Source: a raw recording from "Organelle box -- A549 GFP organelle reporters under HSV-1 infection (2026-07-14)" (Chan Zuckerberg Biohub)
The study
Live A549 human lung adenocarcinoma cells, each well carrying one GFP-tagged organelle marker, are left uninfected or given mCherry-tagged herpes simplex virus 1 (HSV-1) at MOI 3 and imaged on a spinning-disk confocal every 3 h. The collection allows organelles to be compared with and without virus.

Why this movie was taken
It is one of 32 virus-treated fields (wells C4, D4) for this marker; 18 uninfected fields (wells A4, B4) are the controls. It was not chosen for what it shows and may be uneventful. Top left: GFP-tagged MAP1LC3B, a marker for autophagosomes, as a maximum projection that may miss part of the cells' depth. Top right: label-free phase, one plane. Bottom left: the virus's mCherry, which fills infected cells, one plane. Bottom right: Hoechst (DNA), one plane. Six frames, at 0, 3, 6, 9, 12 and 15 h after virus was added; 0.351 µm per pixel. Fluorescence is reduced in size, with gamma 0.7 and fixed contrast; the brightest parts can saturate. Bleaching, drift and focus are uncorrected, and cells can move, divide or detach unseen between frames.

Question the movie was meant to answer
Do the GFP-LC3B pattern, cell shape, nuclear DNA stain and viral mCherry signal change over 15 h after HSV-1 is added, and if so, when and in which cells?

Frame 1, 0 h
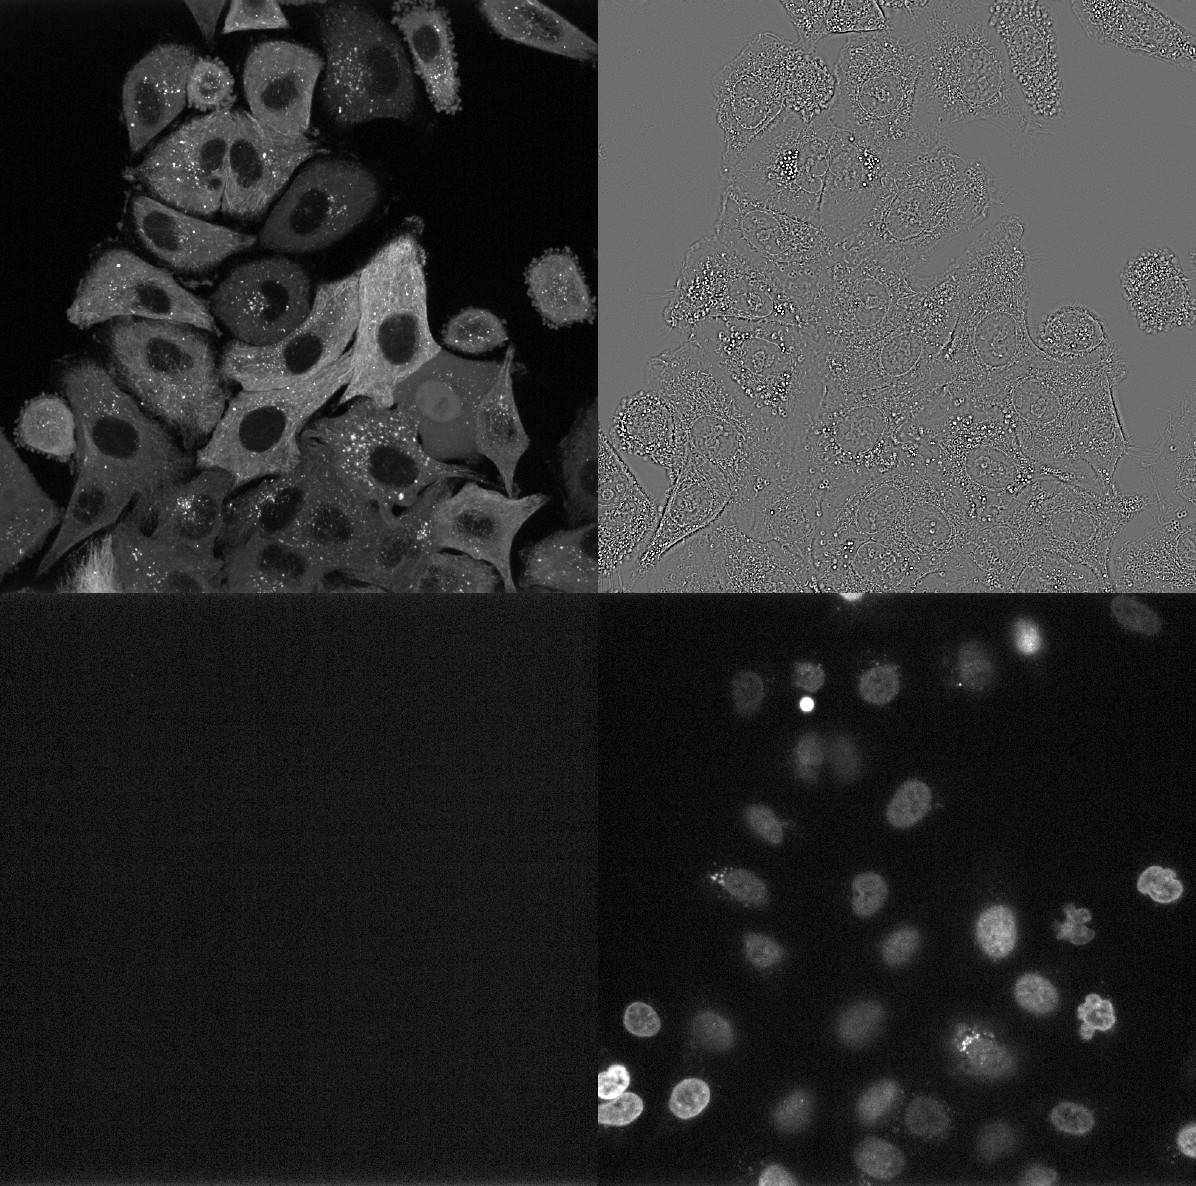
These A549 cells run basal autophagy, the pathway that wraps cytoplasm in membrane and delivers it to lysosomes. LC3B is diffuse in the cytosol until it is coupled to lipid on forming autophagosomes, so GFP-LC3B puncta report how many such compartments exist, not how fast they turn over. HSV-1 delivers its genome to the nucleus and replicates there; in other work its ICP34.5 protein binds Beclin 1 and restrains autophagy. The experiment asks whether LC3B, cell shape and DNA staining change as viral mCherry appears.

No cell yet expresses detectable mCherry, as expected before viral genes have been expressed, so this is the baseline. Most cells are spread, with oval nuclei that largely exclude GFP-LC3B, but their autophagy states differ: some hold a few small puncta, others large perinuclear clusters. The brightest cells show fibrous GFP, probably LC3B on microtubules, its original binding partner. One cell has no obvious puncta and GFP enriched in its nucleus, perhaps an unlipidated pool. The cell richest in puncta also has Hoechst spots beside its nucleus, possibly dye in lysosomes. A few rounded or spindly cells already have lobed nuclei, so these shapes alone cannot later be blamed on infection.

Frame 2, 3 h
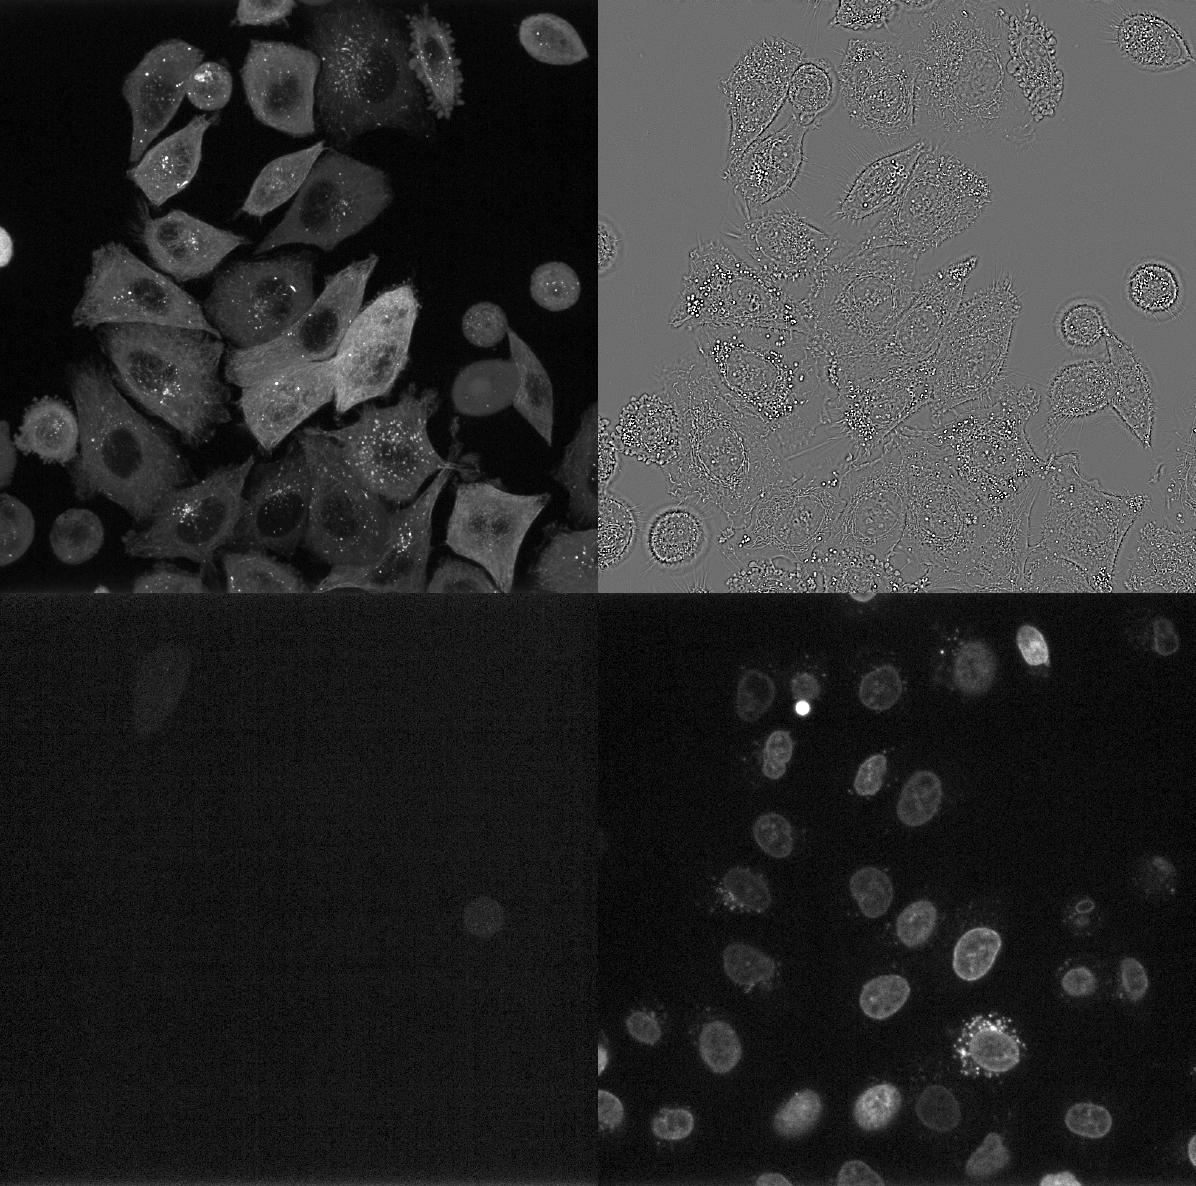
Viral gene expression has probably begun in a few cells by 3 h. Very faint mCherry now fills two: a spread cell in the upper colony and a rounded cell at its edge. The rounded cell was already rounded with a lobed nucleus at 0 h, so its shape is not evidence of infection. Cells without visible mCherry may still be infected, below detection.

The larger change is in adhesion and spreading. Many cells have drawn in and opened gaps, shrinking cell cover from about 62% to 52% of the field, and the touching pair near the top now appears as two separate, narrower cells. Uninfected cells spread over the same interval, so ordinary motility or imaging is an unlikely cause. Signalling from virus entry or early viral proteins is likelier, though an effect of the inoculum itself is not excluded. Microtubule-like GFP now overlies several nuclei, probably because these cells are thicker in projection.

Bright LC3B puncta fall by about half across the field, though some cluster more tightly beside nuclei. Two of three uninfected fields lose nearly as many, so this drop need not be viral; settling after handling is a guess. The puncta-rich cell is an exception and now has many Hoechst spots around its nucleus, consistent with dye in lysosomes. The cell with nuclear GFP has contracted and lost much of that contrast.

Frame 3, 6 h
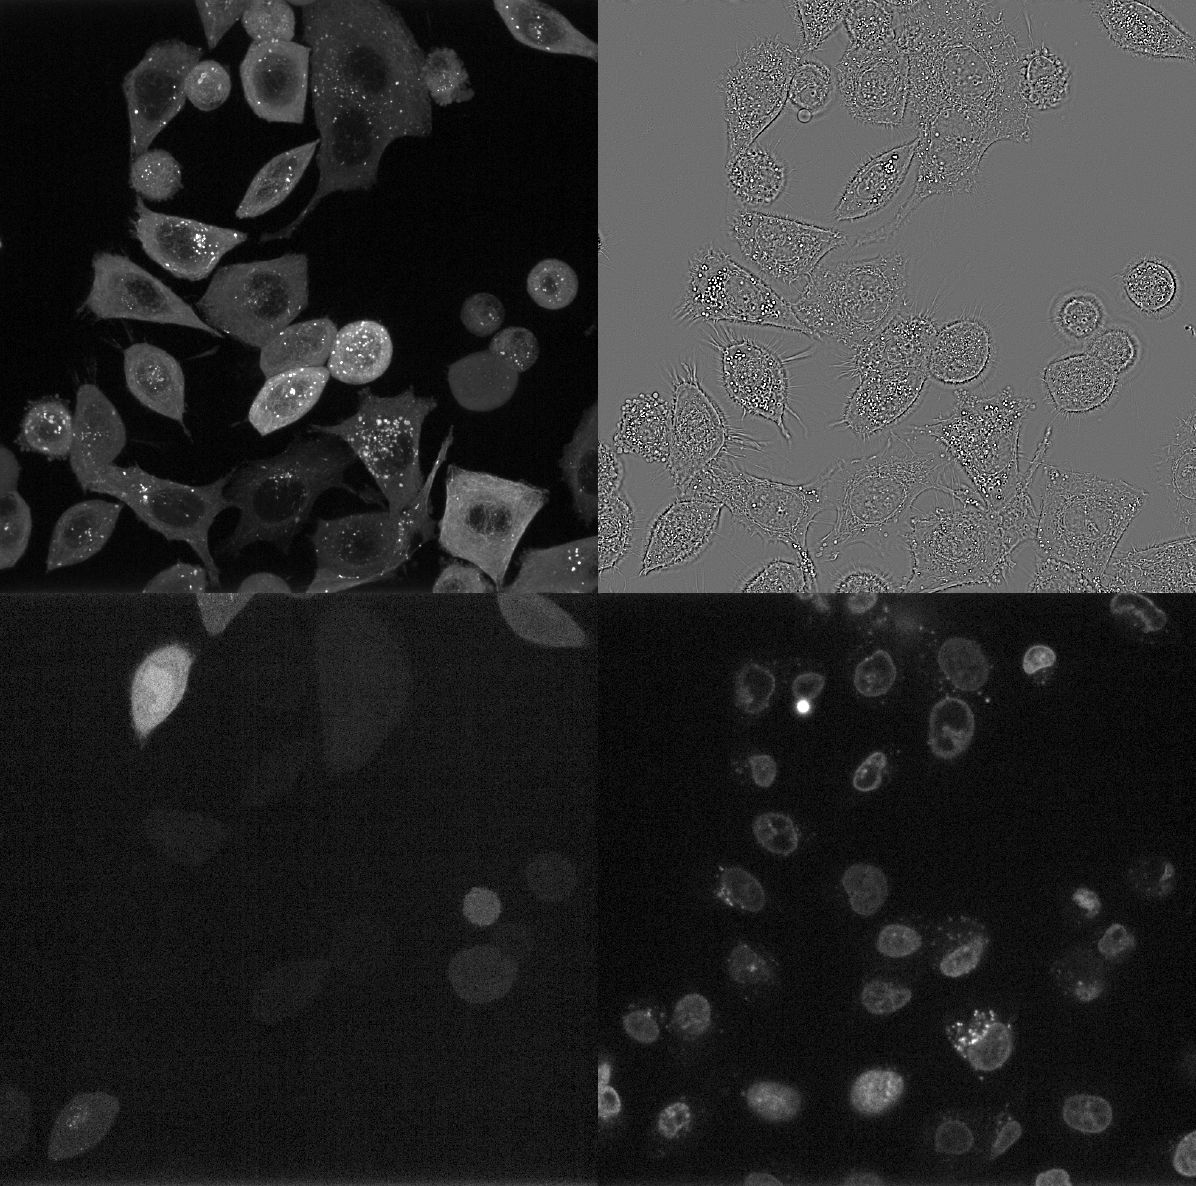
Viral gene expression is now spreading through the colony, but unevenly. Of the two cells flagged at 3 h, the spread upper cell has become by far the brightest for mCherry and the rounded one is moderately bright. Several others now show weaker or barely detectable signal, probably because infection started later or with fewer active genomes.

Fusion has probably begun. The large upper cell and its lower neighbour, separate at 3 h, now form one continuous body with two nuclei and even, faint mCherry. Viral fusion glycoproteins could do this.

Contraction has outrun the reporter: several broad cells are now spindles or balls, some leaving retraction fibres, with little or no visible mCherry. The brightest fibrous cell, now round, has lost its filament pattern and filled with LC3B puncta. Induced autophagy or blocked clearance would both do this, though rounding also concentrates puncta. The strongest mCherry cell has few, which fits viral restraint but does not prove it.

Some nuclei now have Hoechst-poor interiors with stained rims or clumps, rare in uninfected wells and consistent with replication compartments displacing host chromatin. In the fused body the lower nucleus is largely emptied while the upper is not. In a lower-left spindle cell, mCherry spots already sit inside such a nucleus, probably as viral assemblies.

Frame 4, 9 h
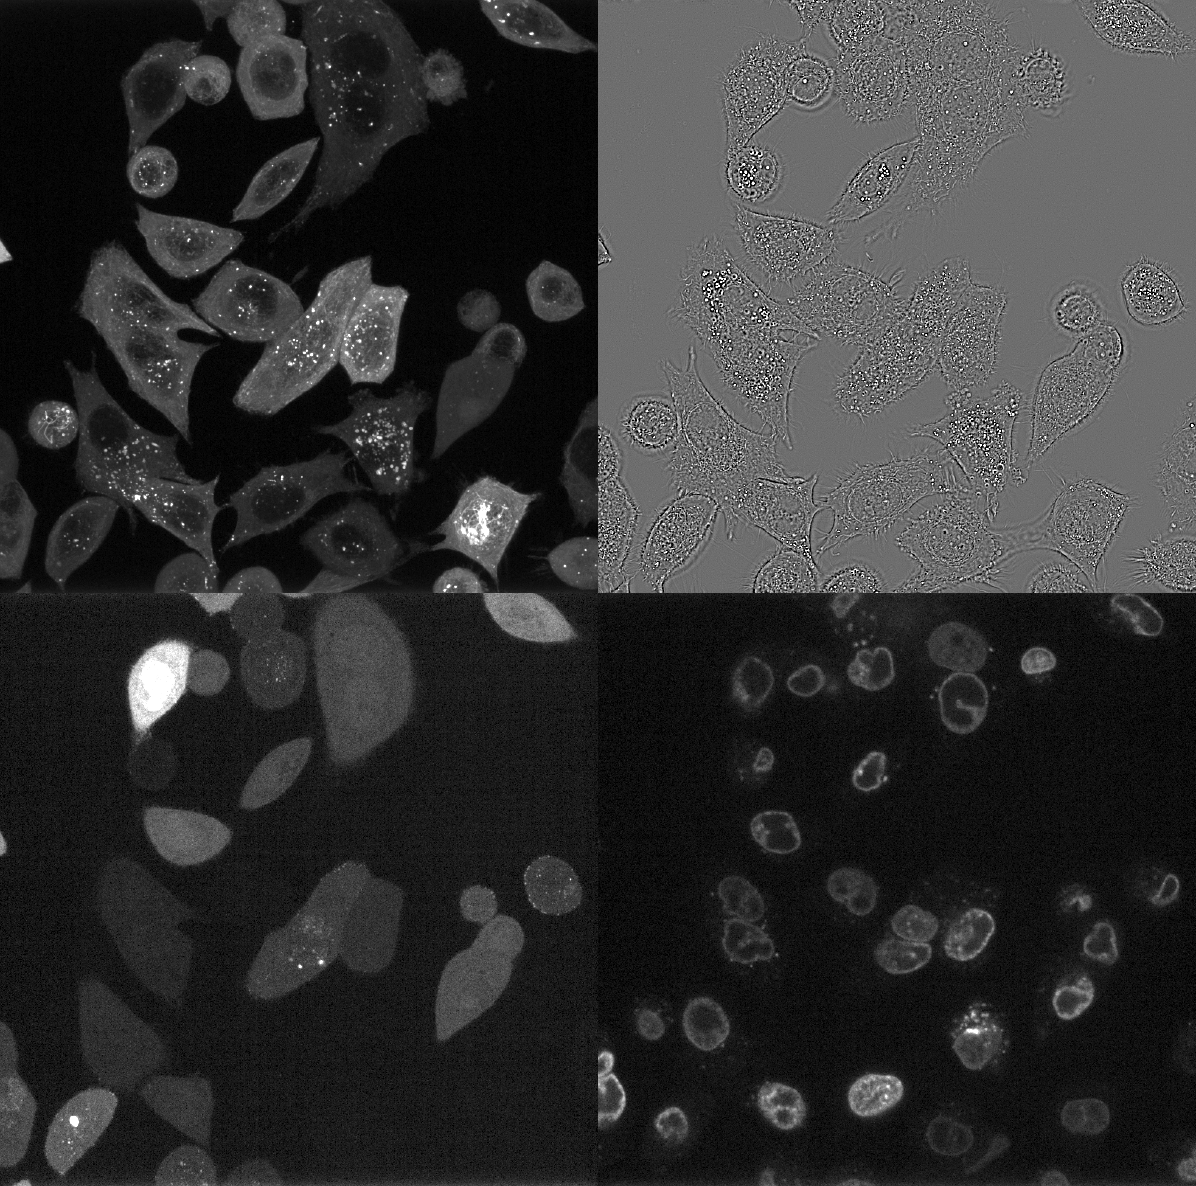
Viral gene expression has now reached most of the colony: weak or undetectable cells at 6 h carry clear mCherry, and the first strong expressor saturates. More nuclei show Hoechst-poor centres with stained rims. The mid-colony cell has such holes before any detectable mCherry, so a cell without visible reporter can already be well into infection. In the central body and a lower-left cell, mCherry spots lie within nuclei, suggesting viral assemblies there.

Contraction was partly reversible, so the 6 h rounding was not simply progressive detachment. The bright round cell has flattened, regained fibrous GFP and kept many puncta, so rounding alone did not create them. Its two unequally bright neighbours now look like one evenly bright body with two adjacent nuclei, and a pair to their left looks similarly merged. Fusion by viral glycoproteins could do this, but overlap is not excluded.

Bright LC3B puncta have about doubled across the field since 3 h, while uninfected wells show no such rise. More autophagosome formation, slower clearance or enlargement of each body would all fit. Cell by cell, LC3B still does not track mCherry: the puncta-rich cell has none detectable, nor does the fibrous polygonal cell, whose GFP has condensed into a bright tangle over its nucleus, perhaps bundled microtubules or clustered autophagosomes.

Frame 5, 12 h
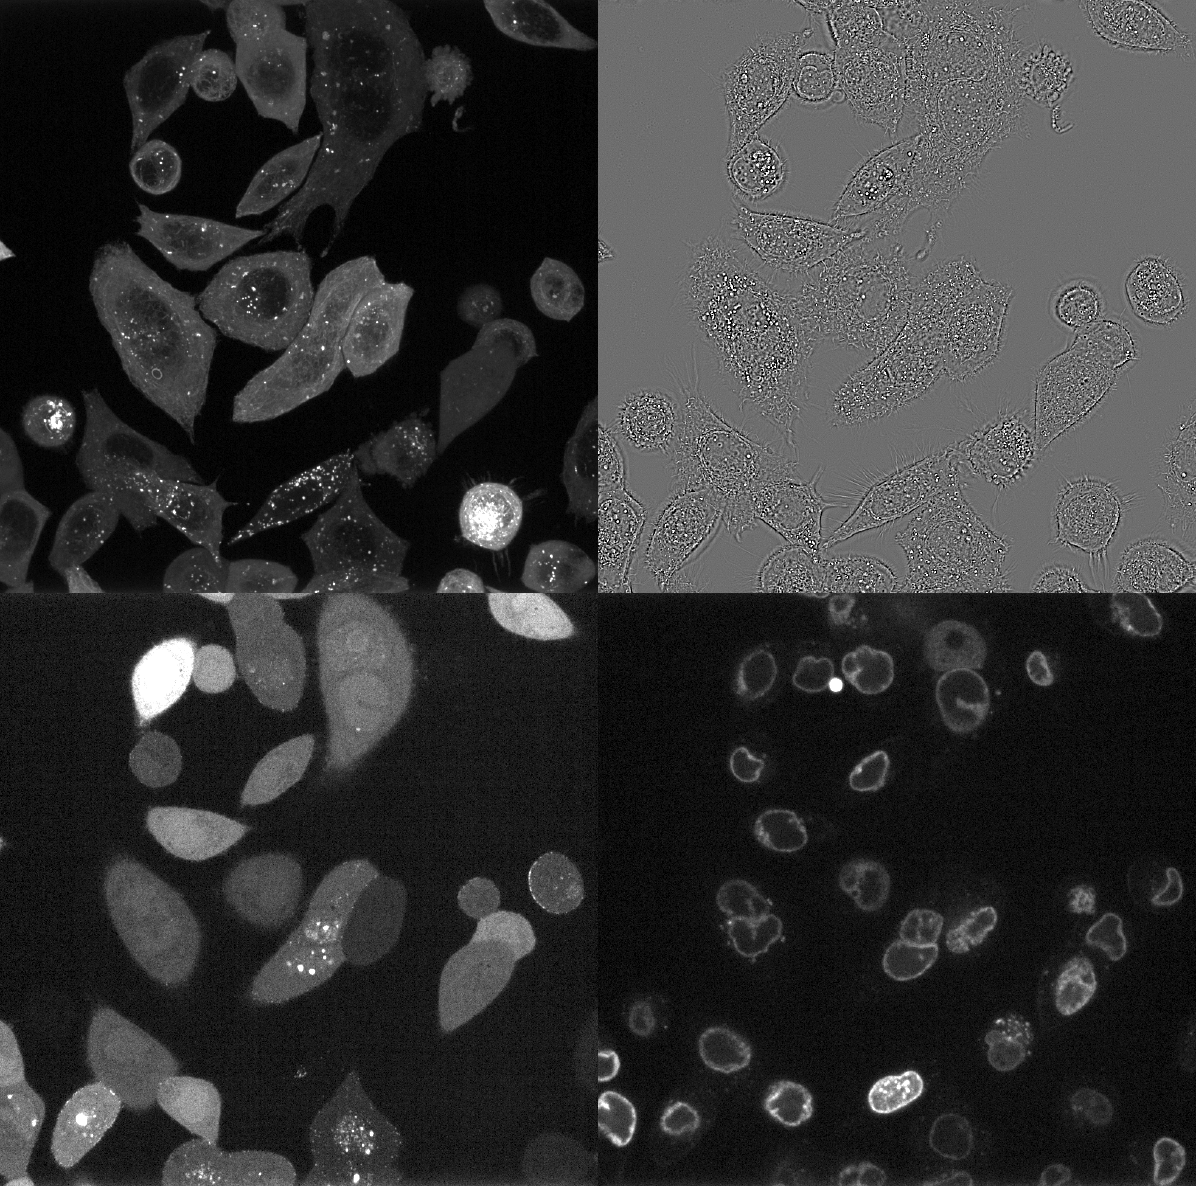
Two kinds of cell are separating. Viral expression keeps rising in most: the mid-colony cell and a lower cell become clearly mCherry-positive, and Hoechst-poor interiors persist. Yet the fibrous polygonal cell, the puncta-rich cell and a left-hand round cell still lack detectable mCherry. The first balls up, packed with LC3B puncta. A newly spindle-shaped cell also becomes puncta-rich; its only mCherry is a small clump and specks along its margin, perhaps particles from infected neighbours rather than its own expression. Poor viral expression plus stress, or cell death, could explain these.

LC3B puncta thin in the two-nucleus central body as its mCherry rises, which fits viral restraint, autophagosome clearance or dispersal. But the puncta-rich cell shrinks and loses about half its puncta without visible mCherry, while the newly positive lower cell gains small ones and the mid-colony cell keeps a perinuclear cluster, so the inverse link is only partial.

Fusion looks likelier for the left pair, which shares a smooth outline and even mCherry, and an upper pair now appears continuous. Matching brightness alone is weak evidence: a right-hand touching pair that nearly matched at 9 h now differs about twofold.

mCherry spots fill the lower cell's nucleus almost as soon as its reporter appears, again suggesting viral assemblies there.

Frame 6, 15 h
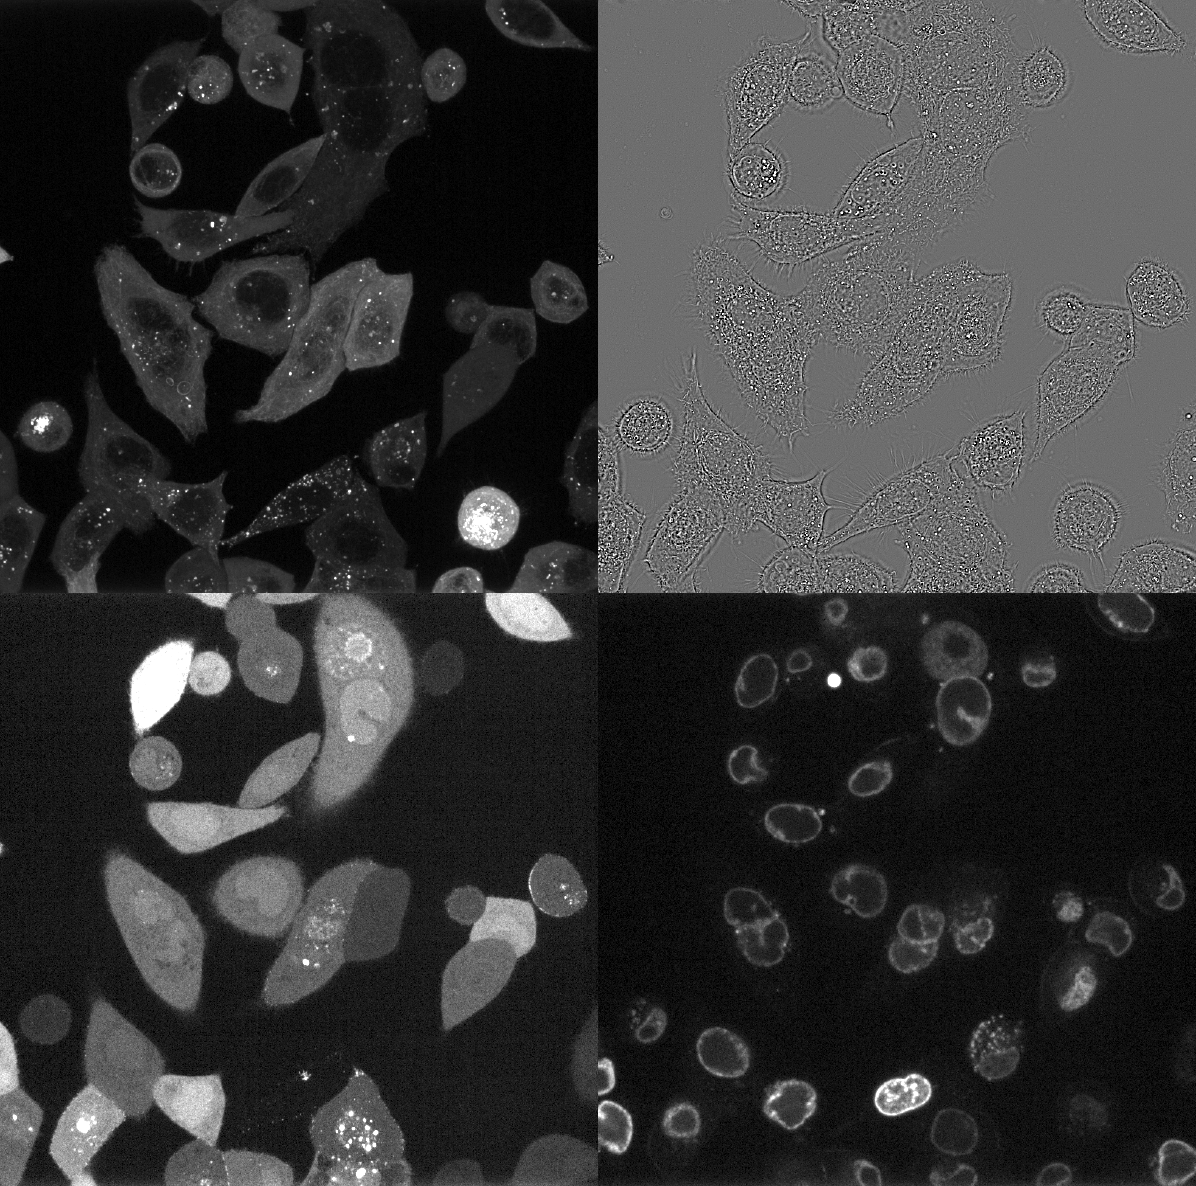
Infected cells are moving deeper into viral expression as reporter reaches late responders: the left-hand round cell and an upper rounded cell now carry faint mCherry. In the large upper cell and mid-colony cell, mCherry brightens over nuclei but leaves dark gaps where Hoechst-rich chromatin lies. That complementarity strengthens the case for chromatin displaced by replication compartments.

The mid-colony cell has lost much of its perinuclear LC3B cluster as mCherry rises, and the lower cell's puncta thin too. Viral restraint of autophagy fits, but so would faster clearance or loss of GFP-LC3B through host shutoff. Bleaching is unlikely to be the whole cause, because GFP dims more here than in uninfected wells. The left-hand round cell gains mCherry while keeping a dense LC3B cluster, so viral expression need not empty a cell of puncta at once.

The fibrous ball and puncta-rich cell still lack visible mCherry. The latter has become angular but has not spread back out; it remains attached with an intact nucleus, so cell death is not shown. The upper pair narrows at a waist but matches in mCherry, leaving fusion unproven; the central body's dim neighbour keeps a sharp border, so contact alone does not mix cytoplasm.

